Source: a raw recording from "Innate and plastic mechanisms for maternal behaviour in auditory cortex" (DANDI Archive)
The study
The authors imaged calcium in excitatory or inhibitory neurons of the auditory cortex of female mice while playing pure tones, recorded pup distress calls, and calls morphed to be faster or slower. They ask how much of the cortex's sensitivity to pup calls is innate, and how experience with pups and oxytocin shape it.

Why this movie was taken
It is a baseline recording from mouse NV25 (C57BL/6), a pup-naive virgin female, before co-housing with a mother and litter; this mouse was also imaged at later stages. In vivo two-photon imaging of a calcium indicator (type not recorded) in inhibitory neurons; a cell brightens as calcium rises with firing. Pup calls with changed inter-syllable intervals were played (the session name includes p26, listed among the prototypical calls), but sound times are not stored, so changes cannot be matched to sounds. One grey panel, 59.14 s, 232 frames about 0.26 s apart, excerpted from raw frames 1358-1591 of 2020. A running mean of 3 frames (0.8 s) and slight spatial smoothing blur fast events; contrast is fixed. No motion or bleaching correction; scale not recorded; orientation may be rotated or mirrored.

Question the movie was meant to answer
Do inhibitory neurons in a naive female's auditory cortex change in brightness while tempo-morphed pup calls are played, and if so which cells, when and for how long?

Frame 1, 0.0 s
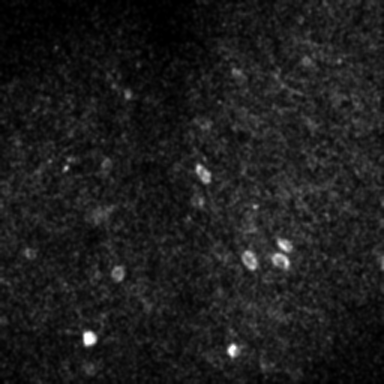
Inhibitory neurons of the auditory cortex, a minority of cortical cells, are being watched here in a living mouse through a calcium indicator. In other work, sound drives such interneurons through thalamic and local excitatory input, and the GABA they release sharpens when and how strongly neighbouring pyramidal cells fire. Firing opens voltage-gated calcium channels, so a cell should brighten within a fraction of a second and fade over about a second or more as calcium is cleared. The recording asks whether these cells, in a female with no pup experience, respond to pup calls whose syllable rhythm has been altered.

At this moment about half a dozen somata stand out, sparse as expected for interneurons. A cluster of three, an elongated cell nearby and a dimmer isolated one show lit cytoplasm around a darker nucleus, the usual look of healthy cells whose indicator stays out of the nucleus. Two compact bodies are brightest and look filled. They may be firing, or they may hold high indicator levels, perhaps in the nucleus too; only later change can separate these. Fainter cells, probably quiet, weakly labelled or out of focus, lie within dim neuropil containing a few thin neurites. One frame gives resting brightness, not a response.

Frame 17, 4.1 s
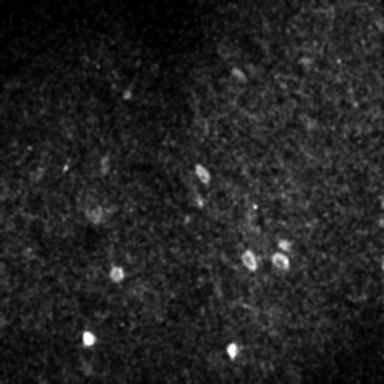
Several interneurons, and the fine neurites between them, are probably starting to fire together. The isolated interneuron stays dim until 3.8 s and is about half again as bright by 4.1 s, but it is not alone: the small body beside the elongated cell and a faint neighbouring soma brighten nearly as much, the neuropil gains about a fifth, and the two large cluster cells rise slightly. Spikes letting calcium in through voltage-gated channels would act this fast, and neuropil signal would come from the same cells' dendrites and axons. Only the onset is visible, and whether a call triggered it cannot be told.

Before this, both filled bodies dip and recover. The smaller is dimmest near 2 s; the larger loses about a third of its signal by 2.6 s, so its brightness is not fixed indicator content. Calcium falling and rising again would explain this. Slight brain movement in depth remains an alternative, because the smallest cluster cell also dims and a thin neurite fades, although the tissue hardly shifts sideways.

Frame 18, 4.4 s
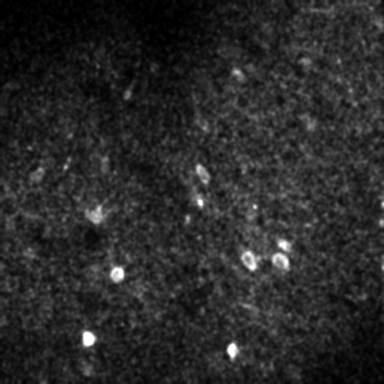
A population-wide burst is building, and the isolated interneuron is only one of its members. Its cytoplasm is clearly brighter than at 4.1 s, and over the same 0.26 s the neighbour with short processes, the small body beside the elongated cell, the smallest cluster cell and, more weakly, both large cluster cells brighten too. The neuropil rises with them, most strongly on the isolated cell's side, as expected if spikes spread into dendrites and axons of many interneurons at once. Spikes are probably adding calcium faster than pumps and buffers remove it, although three-frame averaging stretches a sudden burst into a gradual climb.

Shared excitatory input, perhaps sound-driven, would recruit cells this way. The large cluster cells keep the same ring shape and the tissue does not slip sideways, so movement is a poor explanation. The elongated cell holds steady, so the rise is not a simple gain in illumination either: some cells join strongly, some weakly and some hardly at all.

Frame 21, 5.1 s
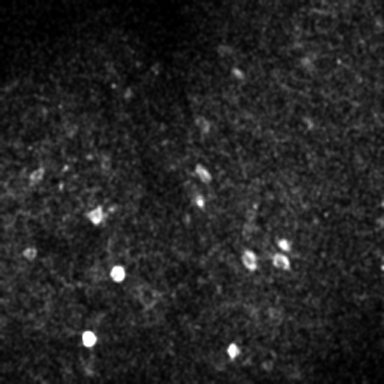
The shared burst reaches its peak. The neuropil is brightest at 4.6 s, about double its earlier level on the isolated cell's side and half again on the cluster's side, and the somata peak at 4.6-4.9 s. The isolated interneuron reaches the display ceiling, hiding its nucleus and its true peak. Against their local background, the neighbour with short processes and the small body beside the elongated cell rise more than fourfold, the smallest cluster cell doubles and the large cluster cells gain a fifth to a third. Two dim interneurons farther out emerge with them. The elongated cell barely responds, so recruitment is broad but unequal.

The neuropil is already falling by 5.1 s while the somata stay high, as expected if calcium clears faster from thin neurites than from cell bodies. Rings keep their shape, so a depth shift explains little of this. A sound could drive such an event; so could a brief change in state, since running onsets raise mean activity of somatostatin and other cells in mouse auditory cortex (PMC10216262). The movie reports neither.

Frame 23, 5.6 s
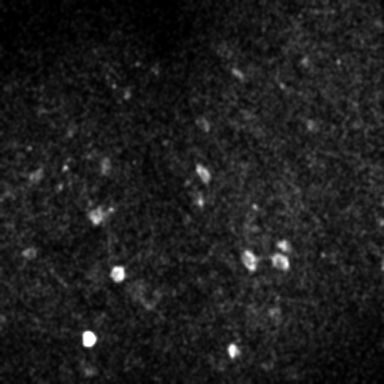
The shared burst is ending. The neuropil is back near its earlier level by 5.6 s, while somata lag behind it. The isolated interneuron is still near the display ceiling at 5.4 s, then loses about a quarter of its peak signal by 5.6 s and shows a darker centre again. Firing has probably slowed or stopped, so pumps and buffers outpace calcium entry; the cell stays far above its starting level because calcium and indicator decay more slowly than they rise.

The other recruited cells fall together. The neighbour with short processes, the small body beside the elongated cell, the smallest cluster cell and the two dim outlying interneurons all fade over the same half second, and the large cluster cells return almost to baseline. Calcium clearance after one common drive explains this best, because the cluster's rings keep their shape and the tissue hardly moves. The larger filled body stays saturated, so its calcium remains high or its ceiling hides a decline.

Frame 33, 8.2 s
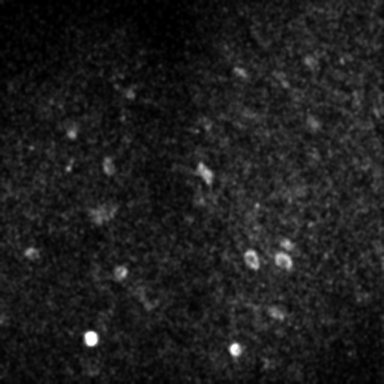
The isolated interneuron is returning toward rest, completing a calcium transient of roughly four seconds that outlasts the shared burst. Its soma loses most of its brightness by about 6.4 s, holds a low shoulder to about 7.7 s, then settles into a dim cytoplasmic ring around a dark nucleus. Spiking has probably stopped or become sparse, perhaps with a few late spikes at the shoulder, letting pumps and exchangers clear calcium while the indicator releases what it bound. The two large cluster cells are steady, so bleaching cannot explain the loss, and the ring's survival argues against simple defocus.

The neighbour with short processes fades over the same period into a diffuse patch, so its decline mixes calcium clearance with some loss of focus. The smaller filled body is lowest at 6.4-7.2 s and bright again near 7.9 s. The tissue begins to slip sideways in this interval, and a soma below the cluster and others far from it become clearer by 7.9-8.2 s, so the smaller body's recovery may be focus as much as firing.

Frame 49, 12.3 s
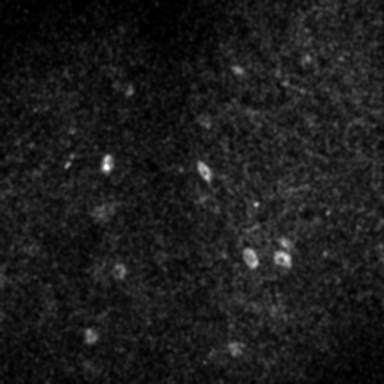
The two filled bodies probably come down from high calcium together. Both begin dimming by 8.4-9.0 s, fall most steeply to 10.2 s and stay low to 12.3 s. The larger keeps nearly its full outline, as expected if spiking stops and calcium is pumped out over about two seconds.

Movement remains a serious rival. The whole tissue slips sideways by a small fraction of a soma's width from about 8 s, is farthest displaced near 10 s and has only partly returned by 12.3 s. The smaller body breaks into a diffuse patch, somata that had entered focus fade, and thin neurites appear at 11.0-11.5 s, then mostly vanish. The two large cluster cells stay bright, so bleaching does not explain the loss.

Meanwhile an oval interneuron beside a short bright neurite brightens in two steps: a first rise to 9.7 s, a dip near 10.8 s, then a climb to the display ceiling in part of its soma by 12.3 s. The second climb comes as the displacement shrinks and the cluster is steady, so renewed firing is probable, but a share of the signal may come from the new imaging depth.

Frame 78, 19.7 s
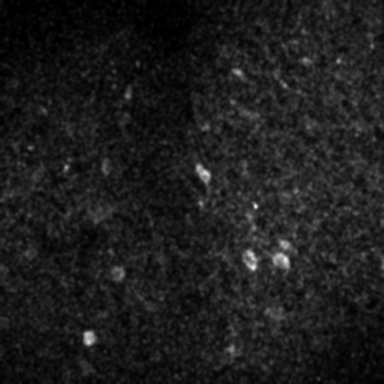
The oval interneuron's calcium falls back, so its peak near 12.3 s was a transient rather than a lasting change. It drops slightly by 12.8 s, holds a shoulder to about 14 s, then fades in steps to near rest by about 18 s. That is slower than the isolated cell's fall, so tapering spikes may be topping up calcium as pumps remove it. The shoulder outlasts the tissue's return from its sideways slip, and the soma keeps its outline, which favours real clearance, though some of the fading could be focus.

The larger filled body goes the other way: it brightens by 13.8 s, stays moderately bright for about four seconds, well below its first high period, and dims again near 18-19.5 s. Renewed, weaker firing is likely. Some depth shift contributes at the start, because the smaller filled body and faint somata below the cluster sharpen as the tissue slips back. They fade again while the larger body stays bright, so focus alone is unlikely.

The cluster, elongated cell and isolated interneuron show no transient here, so these two cells change independently of their neighbours.

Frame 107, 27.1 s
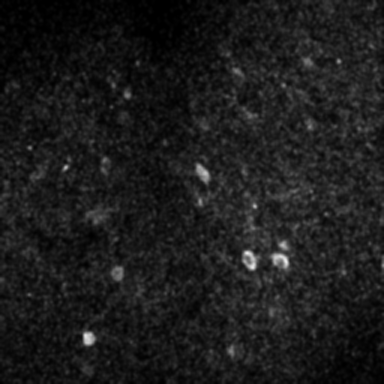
Most imaged interneurons stay near baseline for these seven seconds, with no shared burst. The neuropil is flat, the two large cluster cells hold steady and the oval interneuron remains faint with its outline intact, which makes calcium clearance, rather than focus loss alone, the likelier end to its earlier transient.

The larger filled body is the main exception. It nearly doubles from its low near 19.5 s and then fluctuates, with peaks near 21.5, 23.0 and 24.6 s separated by partial falls, before easing down by 25.6 s without going dark. Because the tissue is almost still, a series of spike bursts on top of slowly clearing calcium is a good explanation. Its signal is therefore a run of brief rises rather than one steady state.

The isolated interneuron brightens mildly over the same seconds, by about a third, while keeping its ring around a dark nucleus; a few spikes could do this. The smallest cluster cell also brightens near 21-23 s and is dimmer at 27.1 s. Weak firing is possible, but so is a slight depth shift, because a nearby bright punctum fades and returns near 24 s.

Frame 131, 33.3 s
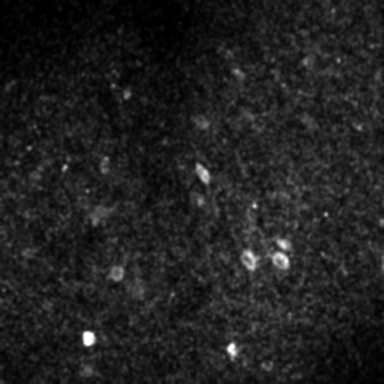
The two filled bodies probably enter a new bout of firing together, within a weak shared rise. The larger keeps fluctuating, with small peaks near 28.7 and 30.0 s, and sinks to its lowest level of the interval by 31.2-32.3 s, as if calcium clearance were outpacing sparse spikes. It then doubles to the display ceiling by 33.3 s. The smaller stays a faint patch until 32.3 s and is bright and compact at 33.3 s.

Other signals rise in the same second. The isolated interneuron gains about 40 per cent, and the neuropil on its side gains about as much, while neuropil on the cluster's side barely changes. The tissue does not slip sideways and the cluster's rings keep their shape, so a depth shift is the weaker explanation, although a faint soma near the smaller body and a diffuse patch beside the isolated interneuron also appear. Shared input reaching part of the field would fit.

The smallest cluster cell and one of its large neighbours brighten slightly on the way up. The elongated cell shows no clear transient, so recruitment is partial and much weaker than near 4.6 s.

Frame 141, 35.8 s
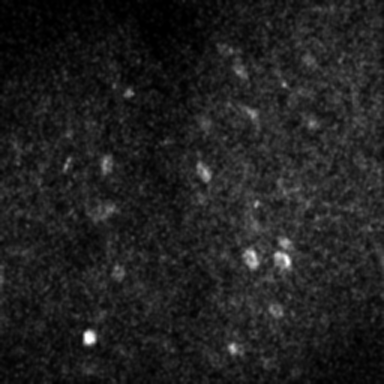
The two filled bodies leave their shared bout one after the other. The larger stays at the display ceiling to about 35.1 s, with its highest signal near 34.8 s, and is already lower by 35.3-35.8 s, though still bright. The smaller is highest near 33.8 s, eases from 34.3 s and is a dim, softer spot at 35.8 s. The pair therefore rose together but did not fall together: the larger probably kept firing for about a second longer, which weakens the idea of a tightly shared drive.

The smaller body's smooth fall over one to two seconds fits calcium clearance, but the tissue is moving in depth as well toward the end. The isolated interneuron loses its crisp ring from about 35.1 s. By 35.8 s the large cluster cells' rings have become uneven, while a soma below the cluster and another with tapering processes farther away come into view. The oval interneuron brightens in that same step, so renewed firing there is only a possibility. The smallest cluster cell merely fluctuates, giving no sign of sustained activity.

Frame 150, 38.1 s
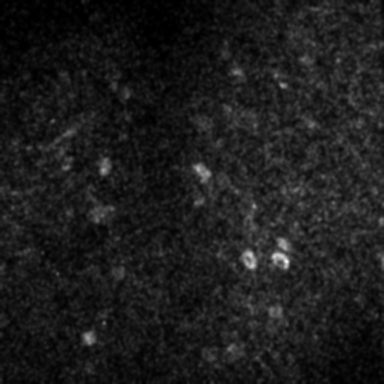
The larger filled body is ending its firing bout, its calcium now being cleared faster than spikes renew it. It is still fairly bright at 36.4 s, loses most of the remainder by 37.1 s and is a modest spot by 38.1 s with a similar outline. Counted from the start of the decline near 35 s, the fall takes about two seconds, as it did near 9-10 s, so the cell seems to alternate between high and low calcium.

Depth movement again blurs the evidence, and the tissue slips slightly sideways near 36 s. The smaller filled body softens into a diffuse patch, the soma with tapering processes fades from about 36.6 s, and a thin neurite appears at 37.9 s. The soma below the cluster is clearest around 36.4-37.4 s, then fades, and the isolated interneuron is unusually dim at 38.1 s.

The oval interneuron shows a sharp ring around a dark nucleus through 37.4 s, at twice its brightness before the slip, then softens. The possible renewed firing I noted there therefore looks more like better focus. The two large cluster cells stay bright, which argues against bleaching.

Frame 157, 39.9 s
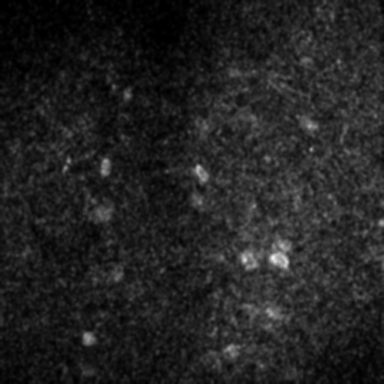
The tissue moves in depth, so the plane now cuts different parts of the same cells. The two large cluster cells still show rings at 38.9 s, then abruptly lose them by 39.4 s, as they would if the optical section left the level of the nucleus and passed through cytoplasm above or below it. One becomes dim and ragged, and the smallest cluster cell spreads into a softer patch. Calcium spreading into the nucleus could also fill a ring, but not while these neighbours blur.

The soma below the cluster is clear to 39.2 s and fades by 39.4 s, just as the small body beside the elongated cell becomes clearer. This order fits passage through focus better than sequential firing.

By 39.9 s a change of another kind may be starting. The neuropil on the cluster's side brightens by about a quarter and the other large cluster cell rises above its level before the shift, although its ring is not yet restored. Shared calcium entry is possible, but while the plane is displaced this cannot be separated from deeper or shallower tissue. The larger filled body stays low, consistent with its bout having ended.

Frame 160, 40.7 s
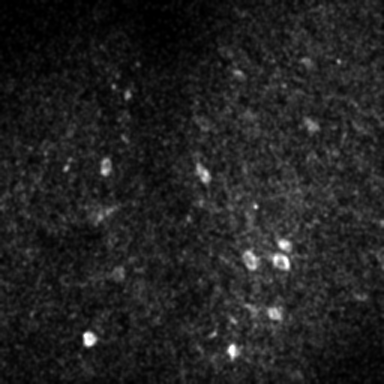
A second group of interneurons and neurites probably fires together, just as the tissue returns to its earlier depth. By 40.2-40.5 s the two large cluster cells regain cytoplasmic rings around darker nuclei, so the plane is largely restored. Their signal does not stop at its old level, though: one large cluster cell overshoots by about 40 per cent, the smallest cluster cell reaches nearly twice its brightness of 37-39 s, and the soma below the cluster is brighter than before. Neuropil on that side peaks near 40.2 s, about a third above its level before the shift, and short neurites light up beside the smaller filled body. Refocusing alone should restore brightness, not exceed it, so calcium entry probably adds to it.

Both filled bodies rise in the same half second. The smaller condenses from a diffuse patch, so focus explains part of its gain; the larger climbs to the display ceiling by 40.7 s, still rising after the cluster has sharpened, which favours renewed spiking. The isolated interneuron hardly changes, so the event is confined mainly to the cluster's side. Movement and firing coincide, so their shares stay uncertain.

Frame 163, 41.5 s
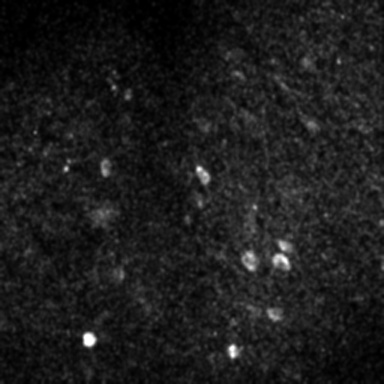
The shared event on the cluster's side is subsiding as calcium is cleared. Between 40.7 and 41.5 s the smallest cluster cell and the soma below the cluster lose about a quarter to a third of their signal, both large cluster cells and the nearby neuropil about a sixth, and the short neurites beside the smaller filled body almost disappear. The large cluster cells keep their rings and the focus is stable, so the fall is more likely decaying calcium than another depth shift. A decline within about a second fits a brief burst that has ended.

The larger filled body does not follow. It stays at the display ceiling to 41.5 s with a compact, steady outline, so continued spiking or slow indicator decay probably keeps its calcium high, although the ceiling hides fluctuation. The smaller filled body stays bright but slightly weaker. The isolated interneuron remains dim. One end of the elongated cell becomes a brighter spot, perhaps from a small change in focus, with no convincing rise of the whole cell.

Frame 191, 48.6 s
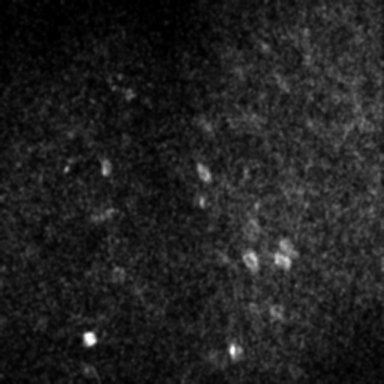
The two filled bodies take separate courses. The larger probably keeps its calcium raised through repeated bursts: it falls by over a third near 43.5 s, returns to the display ceiling by 46.3 s, dips again near 47.6 s and is fairly bright at 48.6 s in the same place. The smaller is brightest near 42.5-42.8 s, then falls by about half by 47.1-47.4 s while the cluster stays in view. Calcium clearance is therefore plausible, and this again weakens the idea of one drive or one focus shift controlling both.

The last step is different. From about 47.9 s the neuropil brightens on the cluster's side of the field, by about a quarter at 48.6 s, where a shared rise in axonal and dendritic calcium is possible. A depth shift is likelier: the punctum near the cluster fades, a soft soma appears above one large cluster cell, the smallest cluster cell spreads out, and the small body beside the elongated cell sharpens. The smaller filled body partly recovers from 47.6 s, before the blur is strongest, so some firing is possible, but its soft halo belongs to this same change.

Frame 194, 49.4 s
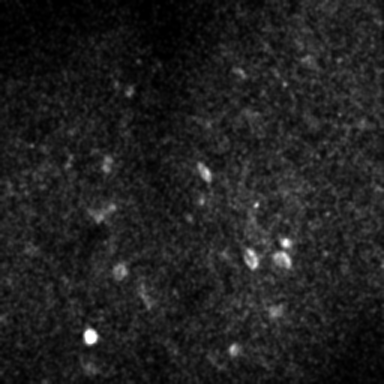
The tissue is moving back toward its earlier depth, so most of these interneurons are returning to the imaging plane, and a few may also fire weakly. The punctum near the cluster sharpens from 48.9 s, and both large cluster cells show clearer cytoplasmic rings by 49.4 s with little gain in brightness. The soft soma above one large cluster cell and the small body beside the elongated cell fade. The neuropil on the cluster's side dims alongside them, which favours depth over shared neurite calcium as the cause of its brightening at 48.6 s, although a brief calcium rise could also decay this fast.

Some cells gain more than refocusing should give. The isolated interneuron regains its ring but ends about half again as bright as before the shift, the neighbour with short processes and the neuropil around them rise by about a third, and the smallest cluster cell condenses and brightens at each step. A weak, brief shared drive could add this, though the tissue is slightly displaced at the time. The smaller filled body loses its bright core by 49.4 s while the larger returns to the ceiling, so the two diverge again.

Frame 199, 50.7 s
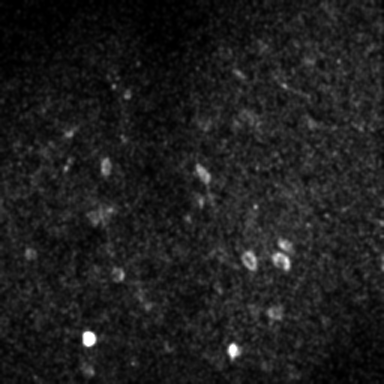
The smaller filled body regains a saturated core, perhaps through renewed spiking, though the plane is still settling. It brightens in steps from about 49.9 s and reaches the display ceiling by 50.7 s. A climb of under a second fits calcium entry, but its outline also tightens and gains a short extension, as if the section had moved closer to its middle.

Several neighbours point to a slightly different depth rather than shared firing. The two large cluster cells show wider, darker nuclei within their rings by 50.4 s, and the oval interneuron sharpens into a clear outline without approaching its 12.3 s peak. A thin process appears from the elongated cell from 50.2 s while the punctum near the cluster fades, and a soma far from the cluster comes into view. The smallest cluster cell goes from a bright compact spot to a broader, dimmer soma.

The isolated interneuron eases back toward its resting level over the same second, as expected if the weak drive suggested at 49.4 s was brief, though focus could contribute. The larger filled body stays saturated, so its calcium probably remains high.

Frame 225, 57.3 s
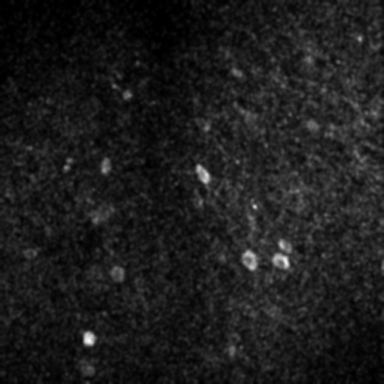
The two filled bodies probably leave their high-calcium state together, but only the larger recovers. The larger is still bright at 51.7 s, has lost over a third of its signal by 53.0 s and is lowest near 54.0 s, with its outline kept. As in its earlier declines, spiking has probably slowed, letting pumps clear calcium over two to three seconds. It climbs again from 54.5 s to a first peak near 55.8 s and a second near 56.8 s, both below its 50.7 s level, and is already easing at 57.3 s. Renewed but weaker firing explains this, and recovery rules out bleaching.

The smaller loses most of its signal between 51.7 and 53.0 s and stays a faint patch. Clearance would fit, but so would a depth shift, because the soma below the cluster also fades and fine neurites appear at the end. The cluster keeps its rings throughout, so any shift is small.

The oval cell brightens slightly near 52-53 s and the isolated cell near 54.5-55.5 s, without repeating their earlier transients. No shared rise in neuropil accompanies the larger body's recovery, so strong activity in this interval is confined to few cells.

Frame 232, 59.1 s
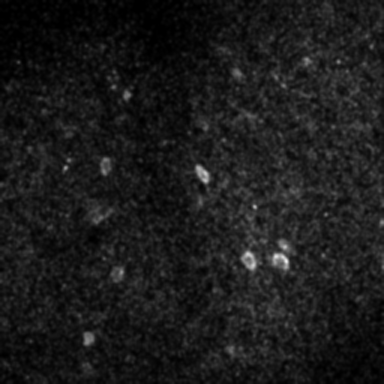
The larger filled body probably comes down again from raised calcium, ending its latest weak recovery. It is moderately bright at 57.9 s, drops clearly by 58.4-58.6 s and is a modest grey soma by 59.1 s, in the same place with much the same outline. Fewer spikes would let pumps clear calcium; counted from its last peak near 56.8 s the fall takes just over two seconds, much like its earlier declines.

The plane is also moving: the neuropil and fine processes on the cluster's side are slightly brighter to 58.1 s and dim by 58.4 s, one thin neurite sharpens as a nearby diffuse soma fades, and the smallest cluster cell softens. The two large cluster cells keep their rings, which argues against a large shift. The isolated and oval cells show no new transient.

Over the minute, these interneurons therefore show two kinds of change: a brief burst shared by much of the field near 4.6 s, with weaker partial ones later, and separate changes lasting seconds in single cells. Without sound times neither kind can be called a response to the calls.

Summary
Inhibitory interneurons, sparse in auditory cortex, admit calcium when they spike. Their indicator brightens quickly and fades over seconds as pumps clear the calcium. The main event is a shared burst: from 4.1 s the neuropil and most visible somata brighten together, peak at 4.6-4.9 s and fall by 5.6 s. Cells differ widely, from more than fourfold against local background to almost nothing in the elongated cell. The isolated interneuron takes until about 8.2 s to return. A weaker, partial rise accompanies the filled bodies at 33.3 s, and another lights the cluster's side near 40.2-40.7 s, as the tissue returns from a depth shift. Between these, activity lies in few cells. The oval interneuron peaks near 12.3 s and is near rest by about 18 s. The larger filled body alternates between high and low signal throughout. Large cluster cells keep their brightness, which argues against strong bleaching. Depth shifts mimic activity, especially in the smaller filled body.

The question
Partly. Inhibitory neurons do change brightness while the calls are played. Many do so together for one to two seconds near 4.6 s; their rings keep their shape and the tissue hardly moves, so this is the firmest activity. The isolated cell's transient lasts about four seconds (4.1-8.2 s). The oval cell changes for about ten (8.5-18 s), but partly while the tissue is displaced. The larger filled body goes through high and low periods lasting seconds: low at 10-13, 31-32, 37-40, 54 and 59 s, high at 4-8, 33-35, 41-42, 46 and 49-51 s. The large cluster cells join only the shared events, and the elongated cell shows no convincing transient. Sound times are missing, so the movie cannot show whether any change is evoked by calls, depends on tempo or is spontaneous. Saturation hides peaks, and uncorrected movement leaves smaller changes uncertain.

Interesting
The shared burst recruits interneurons unequally. Sound could drive it; so could a change in state, since running onsets raise mean activity of somatostatin and other cells in mouse auditory cortex (PMC10216262). Confidence that it is neural is high, in its cause low. Recording sound times, pupil and running, then staining for parvalbumin, somatostatin and VIP, would show what triggers it and which types join.

The larger filled body switches between high and low signal even while the tissue is still (19-34 s). Bursty or tonic firing, perhaps following local network state, would explain this. I am moderately confident that activity contributes; a calcium-insensitive reference marker and a cell-attached recording would test it.

The two filled bodies often rise together (33.3 and 40.7 s) but diverge near 35 and 49.4 s. They may share intermittent input. Confidence is moderate for 33.3 s, when focus is stable, and low otherwise. Fast volumetric imaging, then paired recordings, could decide.

